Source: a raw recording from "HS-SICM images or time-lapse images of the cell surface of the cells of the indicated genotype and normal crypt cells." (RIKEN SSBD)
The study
The authors use high-speed scanning ion conductance microscopy (HS-SICM), in which a glass nanopipette maps surface height point by point without contact or labels, to image live organoid-derived cells. The mouse samples are normal intestinal crypt cells and intestinal tumour cells with combinations of driver mutations (ApcΔ716, KrasG12D, Tgfbr2-/-, Trp53R270H, Fbxw7-/-); the human samples are colon cancer organoid lines with or without TGF-β.

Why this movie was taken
It is the normal crypt recording (C57BL/6 mouse, no stimulus recorded), for comparison with the tumour genotypes; there is one recording per condition. It is a top-down view of the cell surface, inferred to be apical. Colour is relative height by the usual convention: dark brown low, gold, white high. There is no colour bar or lateral scale; the field is probably a membrane patch some micrometres wide, interpolated from about 50 x 50 scan points. 29 frames, listed as 22.5 s apart, 0 to 630 s, with no printed clock. Each frame appears to have been levelled, so overall rise or fall is not shown. Frames are not aligned, so a shift of the whole pattern may be drift. Vertical streaks or steps and single-point specks are probably scan artefacts.
Question the movie was meant to answer (inferred): what does the surface of normal crypt cells look like, and does its relief change over about ten minutes?

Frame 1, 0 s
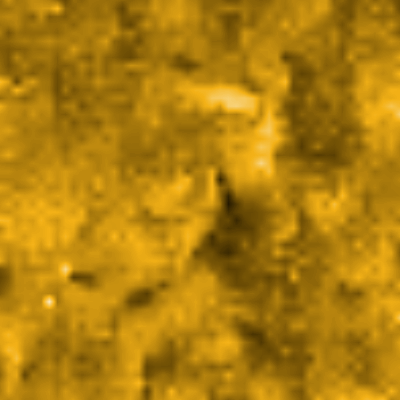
Normal mouse crypt cells, mainly stem and progenitor cells in intact crypts, form a polarised epithelium whose free surface is plasma membrane held up by a thin actin-myosin cortex. In such cells, actin bundles support microvilli, junctional belts tie neighbours together, and actin turnover, myosin tension, and membrane delivery and retrieval continually adjust surface shape over seconds to minutes. The scanning pipette reads only the outcome of that work, as relative height, so the molecules beneath are inferred. The recording asks how rough an unmutated, unstimulated surface is and whether its relief holds or remodels over ten minutes, as a baseline for the tumour genotypes.

At the start the membrane is uneven but lacks any tall, dominant protrusion. A short curved ridge, the highest extended feature, stands above a deep, wedge-shaped hollow with a narrow cleft at its tip, and a broader shallow basin lies beside the ridge. The ridge could be a membrane fold or clustered microvilli; the hollow could be a dip in the cortex or part of a cell border, though no continuous border outline is visible. Smaller oval pits nearby seem too large for single endocytic pits if the field spans micrometres. Individual microvilli are not resolved, and one frame cannot show which features are stable.

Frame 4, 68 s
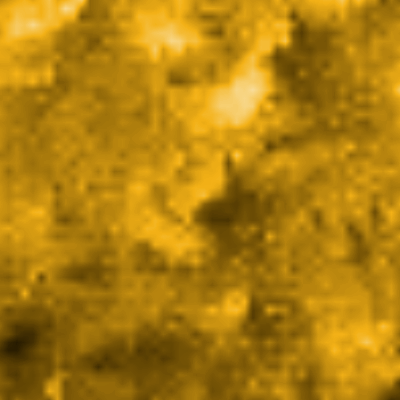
The unmutated cell surface is already remodelling within a minute: the raised membrane changes shape at every scan, while the main depressions hold their places. The curved ridge breaks up by 22 s, reforms as a slanting crest by 45 s, and is a compact mound by 68 s. Because the wedge-shaped hollow and the basin stay beside it, drift of the whole pattern cannot explain this. A flexible fold, probably pushed up by actin assembly and gathered by myosin tension, fits better than a fixed cluster of microvilli, though local swelling over a weakened cortex is possible. The hollow narrows somewhat but persists, so a more stable cortical dip or cell contact may anchor it.

A smaller oval pit lasts to 22 s and is lost by 45 s, perhaps flattened by tension or sealed by uptake. At 68 s the whole surface tips, the lower part sinking as the upper edge rises. This change of slope accounts for about half of the height change at that scan, so most of the new lower-left depth, and the mound's apparent gain over the 45 s crest, are better read as tilt or levelling than as local remodelling.

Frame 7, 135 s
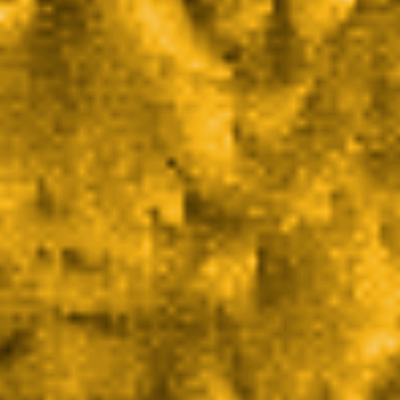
The crypt cell surface lowers and redistributes its tallest elevation within about a minute, as expected of a soft fold rather than a rigid structure. The mound broadens and loses relative height by 90 s and divides into two lobes by 112 s. At 135 s the lobe nearer the hollow lines up with raised membrane farther up as one long ridge, while the other lobe fades. Cortical actin in other cells renews over tens of seconds, so local disassembly and myosin pulling could reshape a fold this fast; fluid or membrane moving beneath could too.

The central hollow widens at 90 s, then shrinks to about a third of that area by 135 s, with one corner still deep, so it is less firmly anchored than I suggested. The dip beside the small lower mound widens instead. Between 112 and 135 s, several features shift the same way, so drift or whole-cell sliding probably adds to the motion, but cannot explain the splitting. The lower-left deep area fades and returns, so it is not clearly an event.

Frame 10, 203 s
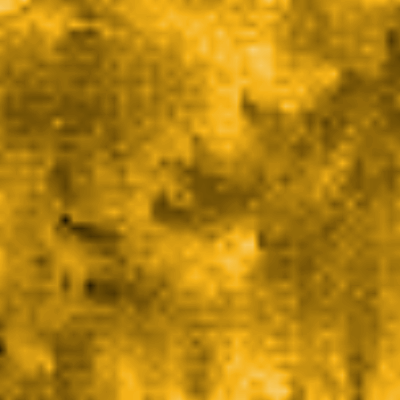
The crypt cell surface now rejoins its raised membrane while its depressions persist, so elevations are reshaped faster than low places are erased. The lobe I described as fading was not lost: by 158 s it meets the long ridge across a narrow cleft, and by 203 s the two form one broad, branched elevation. Renewed cortical actin pushing or local membrane slack could both do this.

The central hollow keeps closing until 158 s, when raised specks break it up and it is at its smallest and shallowest so far. It reopens at 180 s and is about as broad at 203 s, in nearly the same place relative to the ridge and mound, but with only half its area at 90 s. That partly restores the idea of an anchored site, perhaps a weaker cortex or cell contact. Two elongated pits to its left also last through every scan, the upper one sharpening into a slit by 180 s; such persistence favours membrane creases over single endocytic events. Several pits and the mound shift together, probably drift or cell sliding. Meanwhile the dip beside the mound largely fills, which a shared shift cannot explain.

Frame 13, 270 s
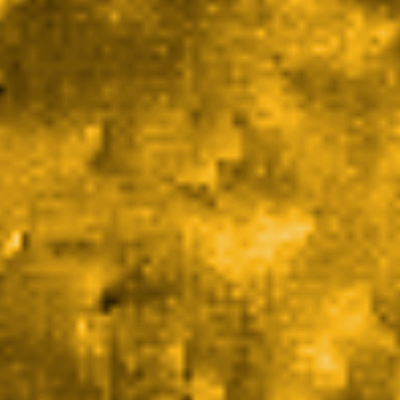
The crypt cell surface moves its main relief from the branched ridge to the mound beyond the hollow, as the whole pattern begins a steady sideways travel of about 5% of the field width per scan. The mound broadens steadily from 225 s and is the dominant elevation by 270 s, while the ridge flattens and loses its branched outline. A second elevation nearby keeps its height and displaces in the same direction. Local actin assembly, slack membrane gathered by myosin, or cytoplasm pushed beneath the cortex could each raise the mound.

The hollow stays open at 225 s, smaller than before, then breaks into shallow remnants as raised membrane steps into it. Its second near-closure suggests a site that repeatedly opens and fills, which weakens the case for a fixed cell contact. The two creases also diverge: the upper fades to a faint groove, while the lower stays deep, so my "persistent" label now fits only the lower one.

Upper features move up and sideways while the lower crease advances less than half as far. Rigid drift alone cannot do that; the membrane is probably stretching or spreading unevenly, although scan distortion remains possible.

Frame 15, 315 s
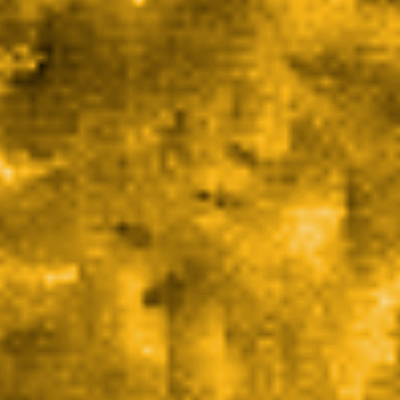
The crypt cell surface reopens depressions that had nearly closed, then partly refills them within one scan, so low places here are reversible rather than simply erased. By 292 s the central hollow is open again and the faint upper crease has deepened and joined the lower one. By 315 s the hollow is mostly filled, leaving a few small pits, and the creases have separated, the upper one now a short oval. Slack membrane folding and unfolding as cortical tension fluctuates could do this; a brief local loosening of the cortex is an alternative. The dominant mound changes in step with the hollow beside it: it shrinks to about half its area as the hollow opens, and regains its height and breadth as the hollow fills, as if the same slack were passing between them. Membrane along the lower crease also rises into a broad band.

The creases, mound and neighbouring elevation move the same way by broadly similar distances, so drift or whole-cell sliding explains much of their displacement, but not the opening, merging and refilling. A small pit farther up outruns them, while the old ridge's notch lags, so the sheet is still not moving as one rigid piece.

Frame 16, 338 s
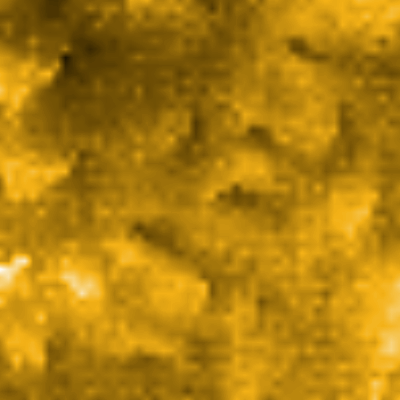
The crypt cell surface spreads its narrow raised band into a broad, low plateau, and the depressions around it are reshaped. Membrane rises where the lower crease was deepest, leaving only a small notch at the plateau's leading edge, while the band's far end sinks. The upper crease, a short oval at 315 s, lengthens into a groove along the plateau's flank, so the fold may be pressing membrane down beside it. Cortical actin pushing beneath a slack patch could do this; cytoplasm displaced from the sinking end would look similar. The small pits left in the central hollow merge into one short trench, so that site is partly reopening.

The former dominant mound loses relative height. Most features again shift the same way, so the tall membrane at the left edge may have been carried into view rather than newly raised.

The lower crease is no longer the durable one I described at 270 s; the upper now outlasts it.

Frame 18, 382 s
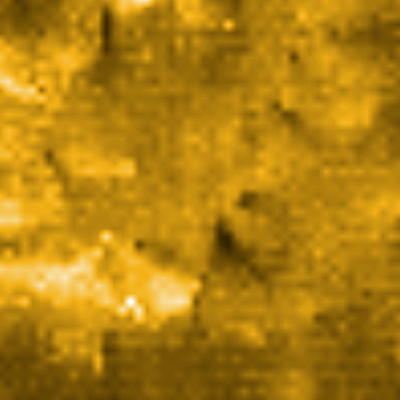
The crypt cell surface gathers its low plateau into a tall ridge while a new, deep hollow opens beside the ridge's leading end. By 360 s the raised membrane forms a narrow, jagged crest (the thinnest line may be partly scan noise), and by 382 s it is a broad, lobed elevation. Its rear continues tall membrane that enters at the field edge, so part of the ridge was carried in; its leading lobe rises more than the shared shift predicts, while the plateau's old front sinks, so that part is local remodelling. The hollow starts as a small pit near the plateau's front and deepens into a wedge, while the old central trench shrinks to a separate small pit. The wedge may have grown from the notch or from the displaced upper crease, so that crease's persistence is now uncertain.

Elevations on the left advance about twice as far as the central pits, partly covering the upper basin, so shared drift is not the whole motion. Membrane may be crowding together and buckling, probably through myosin contraction or actin pushing; cytoplasm shifting beneath, or scan distortion, could contribute. The lower-left sinking probably reflects levelling around the taller ridge.

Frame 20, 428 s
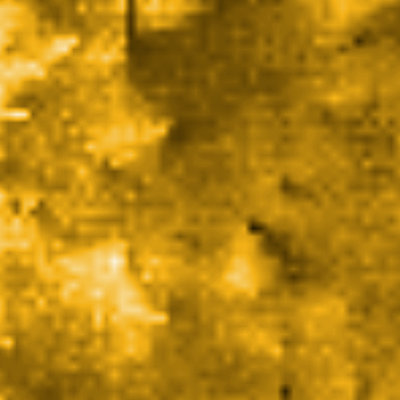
The crypt cell surface drops the leading lobe of its tall ridge within one scan and raises membrane beside the deep hollow within the next, while the ridge's rear keeps its height throughout. By 405 s the lobe flattens into low, patchy relief. By 428 s a compact mound stands where only a thin wall had bordered the hollow. The hollow changes from a wedge into a slanting groove with little loss of area, so the mound rises beside it without pressing it closed. The mound may be the lobe regaining height, or new membrane pushed up by actin or cytoplasm. The small pit beside the ridge widens at 405 s and nearly fills by 428 s, another reversible depression.

The hollow and the central pit continue their shared shift, but the ridge's tall part ends farther back at 405 s, so drift cannot explain the loss of its lobe. The upper basin broadens beside an advancing elevation, although its straight edge may be a scan step. The lower-left low area becomes shallower at 405 s as the slope of the whole surface swings back, which strengthens the levelling explanation for its earlier sinking.

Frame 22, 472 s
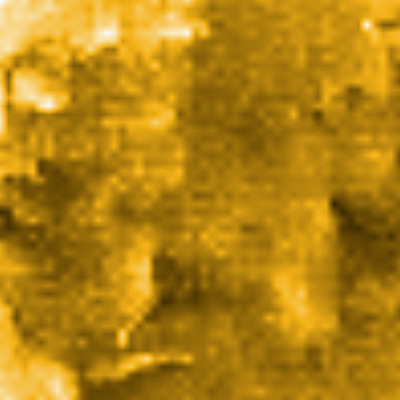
The crypt cell surface lowers its broad left-hand elevation to a narrow, curved ridge and opens a new hollow at its foot. By 450 s that elevation is compact and a small deep pit lies under its leading corner; by 472 s only a steep-sided crest remains, beside a wedge-shaped hollow. Falling and opening together suggest local membrane slack being redistributed, probably as cortical actin disassembles or myosin pulls; fluid leaving from beneath could look similar. A second elevation, tall at the left edge at 450 s, also collapses: by 472 s the membrane carried forward from it is among the lowest in view.

The older groove reopens into a wide depression, while the mound beside it flattens at 450 s and regains height as a long ridge, so raised and sunken membrane can grow side by side. The groove shifts clearly by 450 s while the elevation's peak hardly advances, so rigid drift does not explain their separation.

Tall membrane at the upper-left and lower-left edges may have been carried in, and levelling may exaggerate the lowering. A thin lower crest runs at a slant across several neighbouring scan lines, which favours a real fold over a single-line scan error.

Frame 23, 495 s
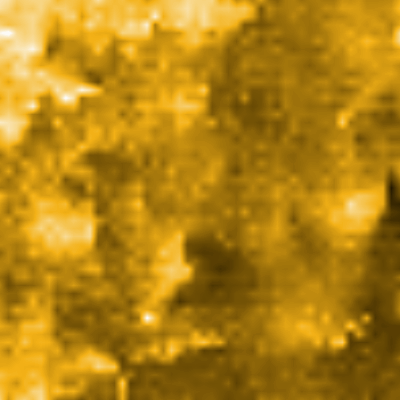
The crypt cell surface raises a new broad mound on the left, enlarges the hollow at the curved crest's foot, and gathers the long right-hand ridge into a compact peak. Most features share an upward, sideways shift, now about 8% of the field width per scan, but the new mound's leading part lies where that shift would have brought low membrane. It stands next to where the left-edge elevation collapsed in the scan before, so membrane here probably falls and rises again within two scans. The mound may combine a modest elevation carried in from the edge with local lifting, probably by actin assembly or cytoplasm pushed beneath the cortex; its straight front could be a scan step.

The curved crest travels with its hollow, which widens from a wedge into a deep basin, so they behave as a linked fold. The long ridge keeps height at its upper end while its middle sinks, consistent with membrane being redistributed along it. The lower-left elevation also loses relative height, although levelling could contribute.

The thin lower crest reappears, shifted with its neighbours and broken into patches, as expected of a real membrane fold.

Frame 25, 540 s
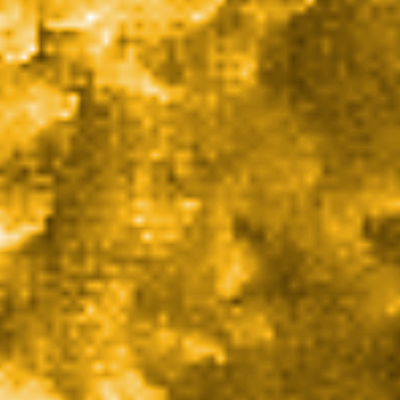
The crypt cell surface flattens its middle relief while membrane crowds together behind the curved crest. The left mound advances faster than the crest, so the gap between them narrows at both scans. The mound stays compact at 518 s, then breaks into low patches by 540 s. The crest shortens to an oval and its hollow becomes shallower, leaving a small pit at one end. They still travel together, supporting a linked fold that is relaxing, probably as cortical actin disassembles or tension pulls slack membrane flat; cytoplasm refilling the hollow could look similar. The right-hand peak also spreads into a low band by 518 s.

Tall membrane at the upper left divides into lobes by 540 s, with a low channel opening between them. The new left-edge elevation was probably carried in, as its advance matches the mound's.

The mound's straight front moved with it at 518 s, making the scan step I suggested less likely.

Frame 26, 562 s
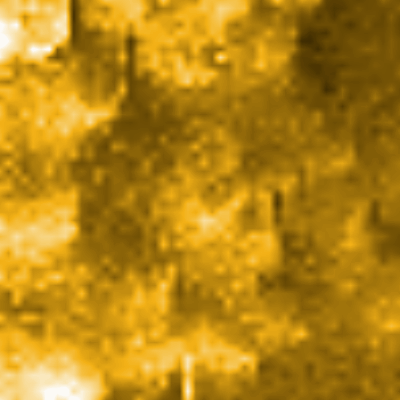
The crypt cell surface joins its middle elevations into one plateau and opens a broad basin behind them. The patches left when the mound flattened regather into a slanting ridge, and the oval crest broadens to meet it, so that breakup was at least partly reversible. The narrow channel beside the left-hand elevations widens into the basin as relief on its far side sinks. Slack membrane drawn forward into the plateau would explain both changes, probably through myosin pulling and actin renewal in the cortex; cytoplasm moving beneath could look similar.

Most features share a sideways advance of about 9% of the field width, the fastest of the recording so far, so the left-hand lobes were probably carried forward, but a common shift cannot widen the basin. The advance is still uneven: the patches move about twice as far as the crest they join and outrun the elevations behind them, which both packs the plateau and leaves the basin. A second hollow deepens between the upper-left lobes, leaving a thin curved wall along its edge. The high lower-left dome was probably carried in too, although it also gains relative height.

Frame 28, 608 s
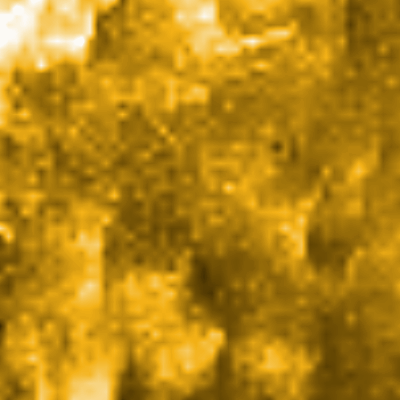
The crypt cell surface takes its newly joined plateau apart and deepens the small dip beneath it into a trench. The plateau's rear loses height by 585 s, leaving mainly a crest at its leading edge, beside a hollow that widens and travels with it. The dip beside the lower ridge broadens at 585 s, then deepens by 608 s. The lower elevated band has already split into two mounds at 585 s, and the groove between them deepens by 608 s to continue the trench. Slack membrane probably spreads as the cortex beneath disassembles, or is pulled inward by myosin; cytoplasm draining from under the plateau could look similar.

Most features keep shifting sideways together, but that cannot split the band or deepen the dip.

Between the upper-left lobes the hollow deepens further at 585 s and fills only by 608 s, as the lower lobe flattens into patches. The upper part of the basin behind the plateau also becomes shallower, while its lower part stays open. The tall lower-left dome sinks sharply by 608 s, though the whole surface tips the same way at that scan, so levelling contributes. The left-hand elevations line up as a long band, although its straight edge may be a scan step.

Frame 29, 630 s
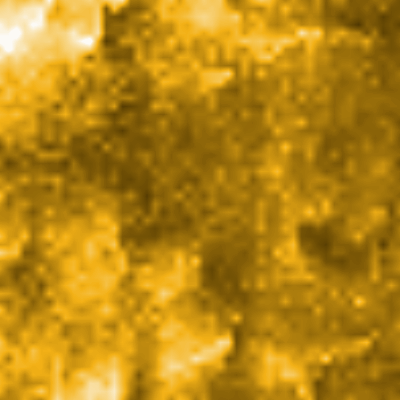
The crypt cell surface is still remodelling at the end, but more gently: once the shared shift is allowed for, this last scan resembles the one before it more closely than any other pair, and the sideways travel has slowed to 2 to 3% of the field width. A broad, shallow valley opens between the tall upper-left elevation and the left-hand band, while the plateau's remaining crest flattens. The valley replaces mottled, intermediate relief and merges with the remnant basin. Membrane just above it rises, so slack may be shifting locally, probably through cortical tension and actin turnover, though levelling could exaggerate the contrast.

The hollow beside the fading crest stays deep and extends back toward it, against the general sideways shift, so drift cannot explain that change. The trench becomes shallower, while the neighbouring lower mound sharpens into a slanting ridge.

The left band's edge advances and loses its straightness, making the scan step I suggested at 608 s less likely.

Over ten minutes, this unmutated surface repeatedly raised, split and flattened folds and reopened hollows, so the tumour comparison has a dynamic baseline. The field also travelled by more than its own width, so the membrane seen now is not the membrane seen at the start. One recording cannot show variability, and the molecular drivers remain inferred.

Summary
Normal crypt cells carry a flexible plasma membrane over an actin-myosin cortex. Cortical tension, actin turnover, membrane traffic and cytoplasmic pressure can all reshape it; the scan shows only the resulting relative height. At 0 s the surface had a modest curved ridge beside a wedge-shaped hollow. The ridge became a compact mound by 68 s, split by 112 s and rejoined by 203 s. The hollow was widest at 90 s, nearly closed at 158 s, reopened at 180 to 203 s, broke into remnants by 270 s and reopened less widely at 292 s.

The main relief moved to another mound by 270 s, then to a tall ridge beside a new deep hollow at 382 s; the ridge lost its leading lobe by 405 s but kept its rear. At 472 s a left-edge elevation collapsed, and a mound rose beside that site at 495 s. A curved crest and its hollow travelled together from 472 s, relaxing by 540 s. A plateau formed at 562 s and was dismantled by 608 s, and a broad valley opened at 630 s.

Sustained sideways travel began at about 180 to 200 s, reached 9% of the field width per scan near 540 to 562 s and slowed by 630 s. It totals about 1.2 field widths, so from about 560 s little or none of the starting membrane is in view. It may be drift or cell sliding, but neighbouring features often moved by different distances, so it was not fully rigid.

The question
The movie answers partly. The normal surface is a gently uneven membrane of broad folds, creases and hollows, without regular microvilli that this sampling can resolve. Its relief clearly changes within tens of seconds: the ridge splits and rejoins (112 to 203 s), the hollow closes and reopens (158, 180, 270, 292 s), and the tall ridge loses its lobe (382 to 405 s). A common shift cannot produce these changes. The spread of heights is about a third greater late than early, but this does not show that the same membrane roughened. From about 340 s the strips entering the field were taller and about a third more variable than the membrane already in view, and several entering strips smoothed as they crossed. Some scans also tipped as a whole (68, 382, 608 s), which mimics local sinking.

The tumour recordings give a first comparison: the spread of heights is smaller in AK, similar in AKT and larger in AKF and AKTPF. With one recording each, levelled frames and no scale, that ranking is tentative. Absolute height, cell borders, molecular causes and variation between cells remain unknown. The surface is only inferred to be apical; in human enteroids the apical face is normally enclosed within the spheroid (PMC6391775).

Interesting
First, the central hollow was most open at 90 s, 180 to 203 s and 292 s, roughly 100 s apart, but each opening was smaller than the last. Actomyosin pulses in the fly amnioserosa recur every 90 to 360 s (PMC4656187), so this may be a contractile site. Confidence is low, with three shrinking openings in a moving field. Drift-corrected, faster scans with a myosin reporter, before and after blebbistatin, would test it.

Second, elevations have their steep faces on one side in all 29 frames, including the first 180 s, before sideways travel began. The steep faces therefore do not arise from that travel and are weak evidence for ruffles or an advancing edge. They face the opposite way in AKT, AKF and AKTPF, so a fixed instrument direction is unlikely; overlapping folds on a sloping cell, or scan settings, are possible. Reversing or rotating the scan would separate these.

Third, crests and hollows often occur side by side and can travel together (472 to 540 s, 585 s), and at 270 to 315 s a mound shrank as its hollow opened and regrew as it filled. A fold and its trough may thus form one mechanical unit sharing membrane slack. Confidence is moderate for the pairing and low for the cause, because levelling can exaggerate contrast. Unlevelled heights with membrane and actin markers, under altered osmotic pressure, would test this.

